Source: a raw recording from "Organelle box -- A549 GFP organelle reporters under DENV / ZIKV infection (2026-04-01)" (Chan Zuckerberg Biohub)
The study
Live human lung adenocarcinoma cells (A549), each well carrying one GFP-tagged organelle marker, were imaged in 3D on a spinning-disk confocal every 6 h, uninfected or infected with Dengue or Zika virus. The collection allows organelles to be compared across these conditions.

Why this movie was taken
It is one of 16 uninfected control fields with this marker (wells C1, C2); this one is from well C2. Left panel: GFP-tagged EEA1, a marker for early endosomes, shown as a maximum projection that may not span the whole cell depth, with gamma 0.7 and fixed contrast; the brightest parts can saturate. Right panel: label-free phase of the same field, one plane only. There is no nuclear or membrane stain shown. Scale 0.352 µm per pixel. Only 4 frames, at 0, 6, 12 and 18 h after the first frame, so cells can move, divide or detach unseen between frames. No virus was added to this well. No correction for bleaching, drift or focus was added. Nobody chose this field for what it shows, and it may be uneventful.

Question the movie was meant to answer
Without virus, how do the cells and their EEA1-GFP signal look over 18 h, and what, if anything, changes, as a baseline for the infected wells?

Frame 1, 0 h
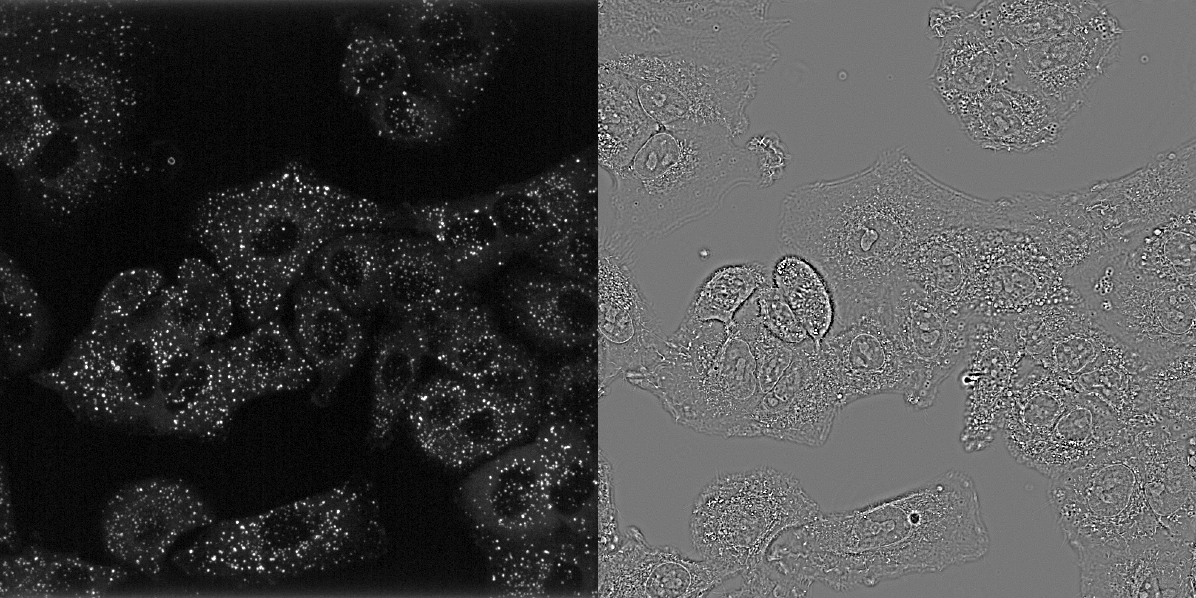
These A549 lung carcinoma cells are sorting what they take in through early endosomes, and GFP-tagged EEA1 marks those compartments. From other work, EEA1 cycles between the cytosol and endosomal membranes: it docks by binding active Rab5 and the lipid PI3P (PMC12162657), then its long coiled coil tethers incoming vesicles so they can fuse. Cargo is then recycled to the surface or sent on toward late endosomes and lysosomes. Dengue virus particles mostly pass through Rab5-positive early endosomes on their way to fusion in late ones (PMC2592694), and Zika generally also enters by endocytosis, so the experiment asks how the number, size and placement of endosomes vary over 18 h without virus.

At the start, the cells form spread, subconfluent islands that cover about three quarters of the substrate, with free edges to move into. Nearly every cell holds many separate EEA1 puncta dispersed through the cytoplasm out to the margins, with no dominant perinuclear cluster in most, over a faint haze that is probably unbound cytosolic EEA1. Nuclei exclude most of the signal; the few puncta over them probably lie above or below in the projection. Brightness differs between neighbours, perhaps through expression level or cell height. Most cells are flat with intact nuclei, but two cells at the free edge of the central island are domed and sharply edged in phase while keeping discrete endosomes, with a third, compact cell tucked between them. They could be recent daughters respreading, or cells sitting partly on their neighbours; one frame cannot decide.

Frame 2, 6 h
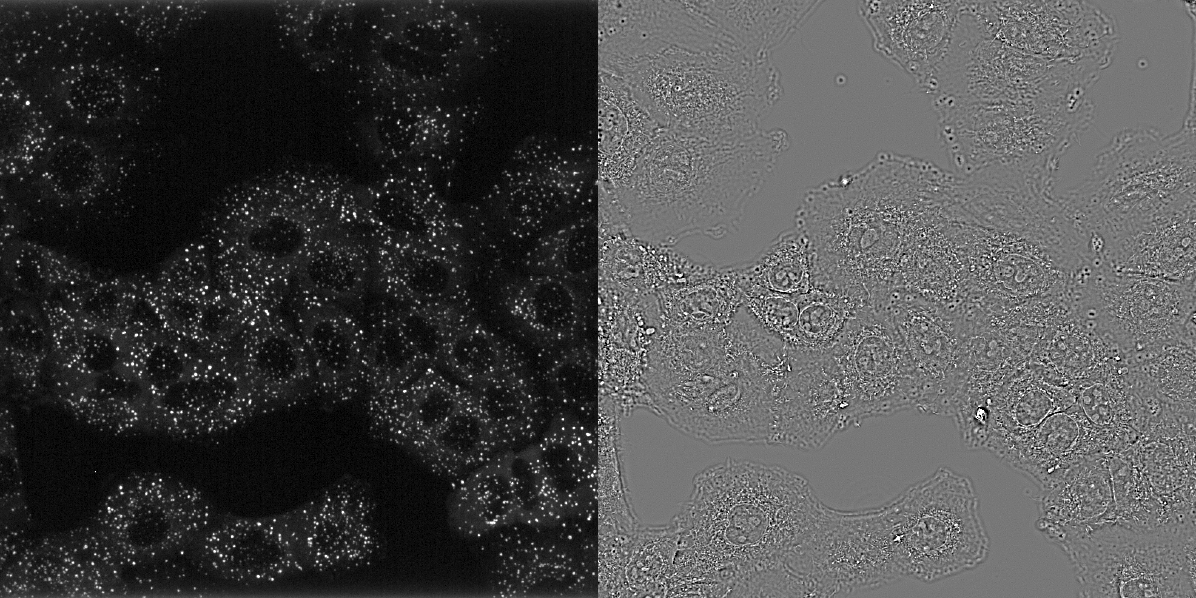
The islands are spreading and joining while their early endosomes keep the same scattered layout. Cells now cover about 83% of the substrate: the central island meets the cells to its left, and the upper group has spread down to meet it. Crawling on lamellipodia and forming new contacts probably did this, though six hours hides the route.

The two domed cells are gone as such; near their place lie flatter, compact cells with clear nuclei, three of them packed together. That fits daughters respreading after division, but identities cannot be traced with certainty. In the lower island, the elongated cell that had one evident nucleus is replaced by two endosome-rich territories, each around its own dark nucleus, so it probably divided; a neighbour moving in is the alternative. No border is resolved between the two, so incomplete separation is also possible.

EEA1 stays in discrete puncta, with no swollen compartments or overall perinuclear collapse. From other work, EEA1 molecules exchange rapidly on and off membranes and tether fusing vesicles within minutes, while the EEA1 compartment itself may be long-lived (PMC7194439). Its stability here therefore suggests that binding, fusion and fission remain roughly balanced as cells move. In the left half of the central island puncta are on average somewhat dimmer than at 0 h, but puncta across the whole field are not. In the lower island, the circular cell has flattened enough to show a clear nucleus, and its brighter puncta could reflect that change in height or focus.

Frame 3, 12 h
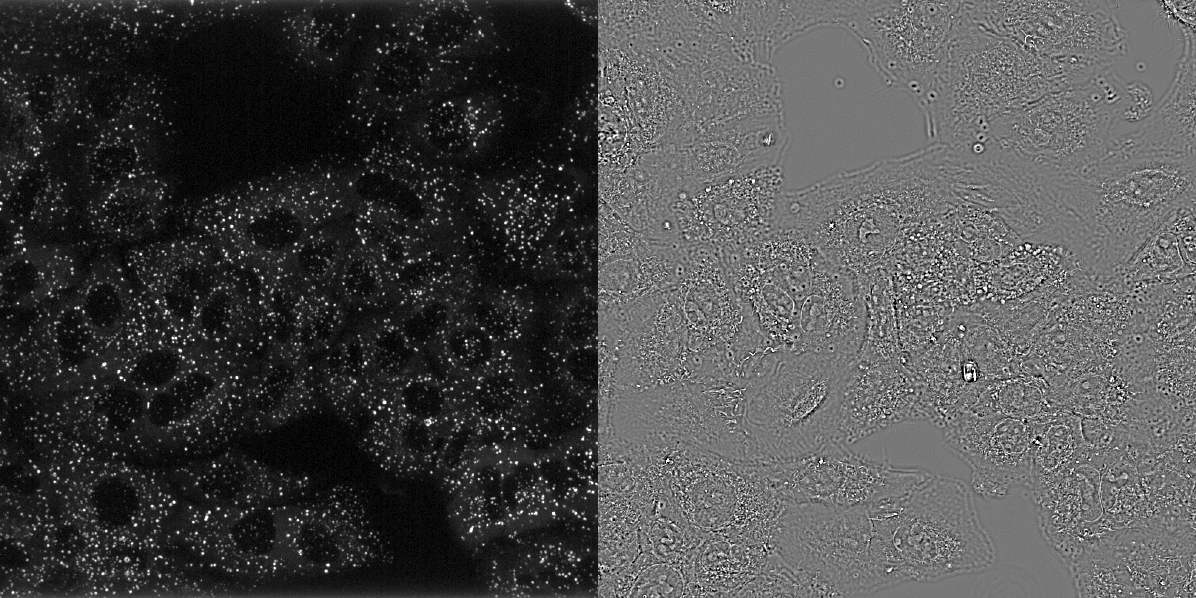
The islands are becoming a nearly continuous sheet, covering about 92% of the substrate, while their early endosomes stay discrete and mostly dispersed. Cells have crossed most of the lower gap, and the upper-left group has met the central island, leaving only smaller openings. Along the new lower seam, phase shows covered substrate with few EEA1 puncta, as expected if flat lamellae advance ahead of the thicker, endosome-rich cytoplasm. Crawling probably drives most of the closure, with added cells contributing, though no division was captured directly.

In one flat cell of the central island, phase shows a dense, granular bar. It lies along the outer side of a lobed, EEA1-poor nucleus, on a strip of cytoplasm rich in endosomes, so it is probably a thick perinuclear ridge of organelles rather than condensed chromosomes. Two other nuclei lie close by with no border visible between them; the cell may be multinucleate, or neighbours may overlap.

The brightest central puncta are a little dimmer than at 6 h, but their apparent size is unchanged at about 0.8 µm, close to what the imaging can resolve, and puncta over the whole field are as bright as before. That argues against general bleaching or EEA1 loss and leaves local flattening, focus or a different mix of cells. One cell to the right of the central group gathers its puncta tightly beside its nucleus, but no field-wide perinuclear collapse or swelling appears, so uninfected cells can reorganise extensively without losing their scattered endosome layout.

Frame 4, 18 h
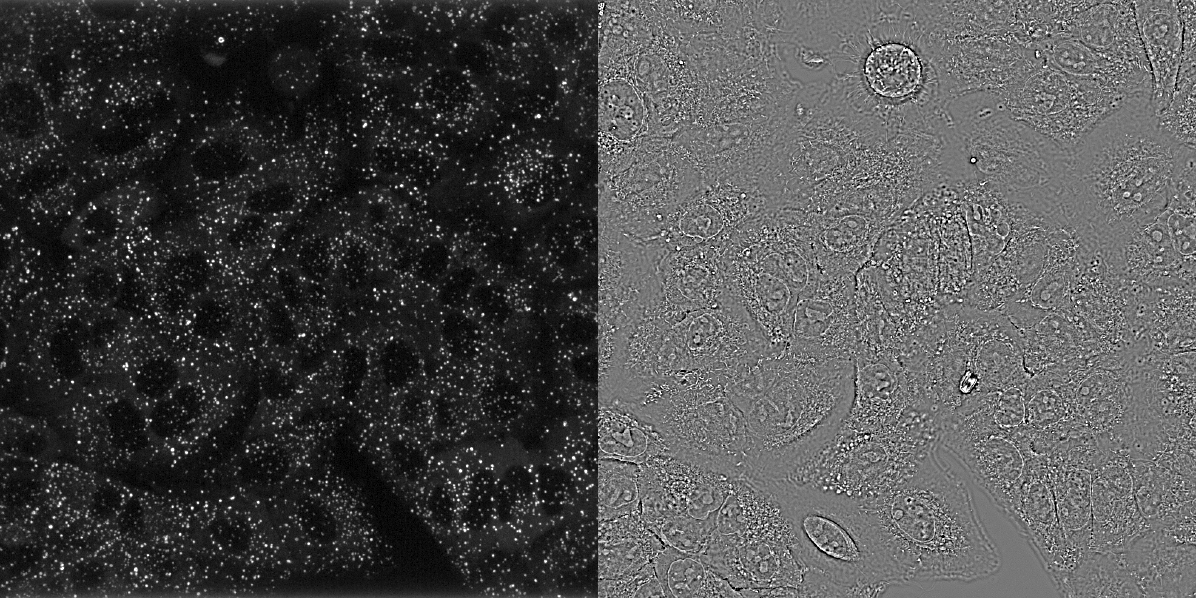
The uninfected cells have nearly finished covering the substrate: cells and thin lamellae now occupy the large upper opening, and the lower gap is reduced to a narrow wedge. Crawling probably drives this, with proliferation contributing. In the centre, several cells are narrow and closely packed, consistent with rising density.

In the former upper gap, a cell has rounded into a sphere about 20 µm across, with a crown of fine retraction fibres still attached to the substrate around it and no nuclear outline in phase. It is probably in mitosis, although cells detaching in interphase also leave such fibres (PMC10165398). It keeps about 18 discrete EEA1 puncta over a faint haze, fewer and somewhat dimmer than in an equal area of the sheet; its height may put other endosomes outside the projection. A cell caught in late division in another uninfected field of this well has the same sparse, dim puncta, so this look is compatible with normal mitosis.

The cell that held the granular bar at 12 h still has a granular crescent on the outer side of an intact nuclear void, which supports a ridge of organelles rather than chromosomes.

Elsewhere EEA1 stays in small, scattered puncta of about the same brightness as at 12 h. The cell to the right of the central group, or another in the same place, still gathers them tightly around its nucleus, so the baseline includes individual variation, but no field-wide swelling or perinuclear collapse.

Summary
These A549 cells carry endocytosed cargo through early endosomes, where, from other work, EEA1 binds Rab5 and PI3P and tethers incoming membranes for fusion. At 0 h the cells formed separate islands, with EEA1 in many discrete puncta spread out to the cell margins. By 6 h the islands had spread and begun to join. Two domed cells had given way to flatter cells, and one elongated cell in the lower island to two endosome-rich territories, which probably reflects division. By 12 h the cells formed a nearly continuous sheet, with thin, endosome-poor lamellae along the newly closed lower seam. By 18 h only a narrow lower wedge was clearly open, the central cells were crowded, and one cell had rounded up amid retraction fibres, probably in mitosis. Crawling and proliferation probably both contributed. Throughout, most cells kept scattered endosomes, so the steady-state layout survived extensive remodelling. The exchange of EEA1 and the fusion of endosomes, which take minutes or less, were not resolved.

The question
The movie answers this partly. All four frames show that uninfected cells keep discrete, dispersed EEA1 puncta with no field-wide perinuclear clustering, swelling or loss; single cells can cluster them, as one does at 12 and 18 h. What changes most clearly is cell coverage, from about 74% of the substrate at 0 h to 83%, 92% and about 99%. The typical brightness of a punctum over the whole field and its apparent size (about 0.8 µm, near the resolution limit) stay nearly constant. Only in part of the central island are puncta dimmer later, much of that already by 6 h, and cell mixing, height or focus could explain it. Detected puncta per covered area rise by about a quarter. Infected wells should therefore be compared at matched times and local densities. One field without cell segmentation or a nuclear stain cannot give endosome counts per cell, division rates or death rates.

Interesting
1. EEA1 puncta become denser per covered area as the sheet closes (about 68 per 1000 µm² at 0 h, 86 at 18 h) without becoming brighter, and two other uninfected fields also rise. Packing thicker cytoplasm into each area could do this, as could more endosomes per cell or a focus change. Confidence in the rise is moderate, in its cause low. Seeding at several densities and counting puncta per cell in full z-stacks, with a membrane and a DNA stain, would decide.

2. The cell rounded at 18 h in the former upper gap keeps discrete EEA1 puncta, but fewer and dimmer than its neighbours. A late-dividing cell in another uninfected field of the well looks the same, so EEA1 may partly leave membranes in mitosis, although endosomes outside the projection could explain both. Rounding is clear, and mitosis is likely but not proven. Five-minute imaging with a DNA stain, a death dye and full depth would decide.

3. In the lower island at 18 h, a smooth, sharply edged oval in phase overlaps an EEA1-poor void where a nucleus lay at 12 h, and holds nucleolus-like spots. It is probably that cell's nucleus, raised or condensing before mitosis or during death; a small cell lying on the sheet is less likely. Confidence is low. DNA, membrane and caspase markers would distinguish them.

